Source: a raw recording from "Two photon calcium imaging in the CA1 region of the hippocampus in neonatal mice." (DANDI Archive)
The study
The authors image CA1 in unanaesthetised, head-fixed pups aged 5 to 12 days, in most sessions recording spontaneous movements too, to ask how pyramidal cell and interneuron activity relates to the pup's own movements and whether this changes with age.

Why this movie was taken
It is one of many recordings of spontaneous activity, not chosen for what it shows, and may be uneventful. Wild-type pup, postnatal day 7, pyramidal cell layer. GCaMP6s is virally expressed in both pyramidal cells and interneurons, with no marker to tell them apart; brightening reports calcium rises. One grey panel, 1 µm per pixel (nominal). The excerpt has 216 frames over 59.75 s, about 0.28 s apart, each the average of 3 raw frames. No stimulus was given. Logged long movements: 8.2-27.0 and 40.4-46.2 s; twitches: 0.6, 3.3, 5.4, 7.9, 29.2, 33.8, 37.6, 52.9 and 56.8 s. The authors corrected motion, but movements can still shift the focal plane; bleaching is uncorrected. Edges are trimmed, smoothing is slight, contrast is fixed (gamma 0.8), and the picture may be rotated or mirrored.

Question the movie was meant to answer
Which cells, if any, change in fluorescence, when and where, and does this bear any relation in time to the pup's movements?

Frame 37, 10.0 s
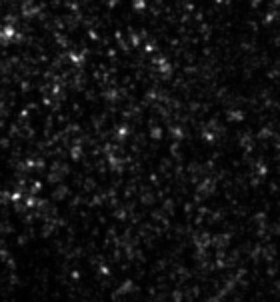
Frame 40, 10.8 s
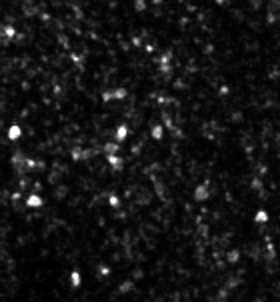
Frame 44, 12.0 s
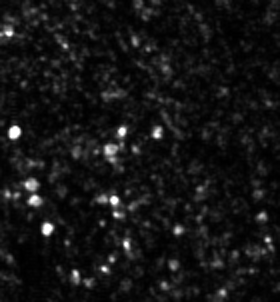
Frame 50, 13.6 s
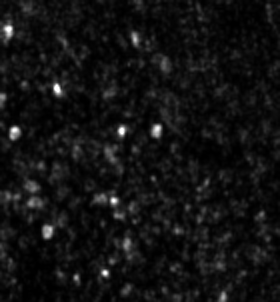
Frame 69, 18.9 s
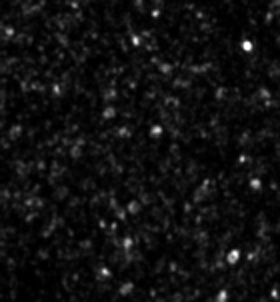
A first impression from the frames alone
One compact cell is bright in both long movements and dark in the rest between them. Seen: the cell is absent at 0-8.3 s, appears by 10.0 s, and is bright for most of the first long movement with a dip near 17 s. It dims at 28.9-30.6 s and is missing or faint at 32.2-40.9 s. It is bright again at 42.5-47.8 s and fades by 49.5-51.1 s. It thus switches on about two seconds after each movement onset and off a few seconds after each end. The summary says long movements contain bouts rather than sustained activity, and this cell looks like an exception. Inference: it could be a movement-state-related interneuron or a process of one. A sustained posture-linked focal shift could mimic this.

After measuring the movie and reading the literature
One spot brightens in both long movements
In a week-old mouse's hippocampus, one small spot brightens about two seconds into each of two long movements and fades over several seconds afterwards, but five other spots also brighten clearly in both, two movements are too few to prove a link, and a small shift of the tissue is not ruled out.

Two tests the claim needs cannot be run here: following this cell through the session's other long movements, and checking it against a calcium-independent channel. The other session from this pup is a different field or plane. What follows concerns one spot in two movements.

Seen: a compact spot near the bottom of the field, about 7 µm across, is nearly dark before the first long movement, bright through most of it, dark in the rest, and bright in the second: 0.06, 0.51, 0.08, 0.62, 0.05, over a flat local background. It reaches half-height about 2 s after each onset and decays over 4-5 s after each end. It is not a clean switch: it dips near 16.7 s, ramps in the second movement, and flickers weakly at rest. No clear rise followed any of nine twitches.

The likeliest reading is a neuron, or part of one, active in 2 of 2 long movements. Its cell type and cause are untested.

Evidence against a strong claim: at zero lag the circular-shift p is 0.083. With a calcium-decay model the best-of-206 p is 0.046, but 10 of 206 ROIs passing the spot's own threshold is a count reached by 6.5% of shifts, and 13 ROIs are as extreme in the opposite direction. It is not alone: 6 of 206 ROIs brighten by more than 0.15 in both movements, with onsets from 2.1 to 10.7 s in the first; 4 ROIs darken as much. 

Tissue displacement is not excluded. With bright structures masked, the two rests resemble each other (0.95) more than movement resembles rest (0.73). A texture index follows the spot late in the movie, but a control at 72 centres shows this everywhere in the field (median r 0.78). So the field changes with movement, through focus or widespread activity, and the test cannot separate them. The size of the brightening, its slow decay and the weakly related neighbours favour calcium.

Processing: three-frame averaging and smoothing cannot create a rise lasting many seconds; imaging one plane could, through focus. The clip is about 5% of the session (648 of 12,500 raw frames), so excerpting could make two coincidences look like a rule.

Other movies with long movements hold 2 of 175 and 3 of 232 looser examples. The source paper reports movement activation of pyramidal cells and interneurons before P9 and counts movement-associated cells; adult early-born GABA cells are mostly active throughout locomotion (PMC7486410). What remains new is one illustrative trace.

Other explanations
1. Movement-linked focal shift, about 25% as main cause. For: with the target and bright pixels masked, dim texture within 45 px is more alike between rests (0.95) than between movement and rest (0.73; movement-to-movement 0.79), and a local texture index follows the spot after 41 s. Control run: the index follows the spot at all parts of the field (r 0.62-0.91 at 5-95%, median 0.78 over 72 centres; near it 0.81-0.87; >100 px away median 0.75), so a field-wide change of plane or of activity accompanies movement; the test is not specific to this spot and does not clear it. Counts are split: 15 ROIs rise and 1 falls by >3 SD in both movements, which favours activation, but by >0.15 it is 6 up and 4 down, as a plane shift could give. Against: texture change is small beside the brightening, onsets of the 6 ROIs range from 2.1 to 10.7 s in movement one and 0.2 to 3.2 s in movement two, and decay outlasts movement. No structural channel exists to settle it. 
2. Chance alignment, about 30%, compatible with real calcium. For: 10 of 206 ROIs have p<=0.023 against a null median of 4, a count reached by 6.5% of shifts, and 13 of 206 are equally extreme in the negative direction; 9 ROIs at r>=0.6, reached by 7.4% of shifts. Against: the top-ROI corrected p is 0.046. 
3. Neuropil or whole-field brightening, under 5%: annulus flat. 
4. Bleaching, repeated frames or display, under 2%: two rises, no duplicates.

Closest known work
Nearest: PMC9363116 (opened, source): same preparation and ages; movement-activated pyramidal cells and interneurons before P9, movement-associated cells counted. Left as new: only one spot's time course through two long movements, which is an illustration and not a new finding. PMC7486410 (opened): in adults, 9/9 early-born CA1 GABA cells are recruited by locomotion, mostly for the entire locomotion period. Same pattern; differs in age, genetic marker and treadmill running. PMC6428725 (opened): adult CA1 oriens interneurons, calcium during locomotion versus immobility; differs in age and layer. PMC7438055 (opened): DeepCINAC; pup CA1 movies show interneurons and pyramidal cells with different calcium dynamics, and it warns of overlap and movement contamination. PMC10808551 (abstract only): PV interneurons in adult mice rise with running speed.

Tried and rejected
Retesting the same cell in the same pup's other session: fields did not register in any of eight orientations (peaks 0.07-0.08, against 0.87 for halves of the main movie). Uniqueness: rejected, 9 ROIs reach r>=0.6 and 6 brighten by >0.15 in both movements. First texture comparison (mov1b-mov2 0.87 against mov2-restB 0.67) could be contaminated by the target's halo; masked, it shrank (0.85 against 0.75). Local texture index as evidence for a local focal shift: the control at 72 centres showed that it is field-wide. My earlier statement that no corrected test survived was too strong against the cell: the best-of-206 p is 0.046, still from two movements. Shared jitter: fast fluctuations are uncorrelated on average with other ROIs, median 0.08, but the 5-95% range is -0.43 to 0.47, so some share them. Literature searches found no single-cell match.

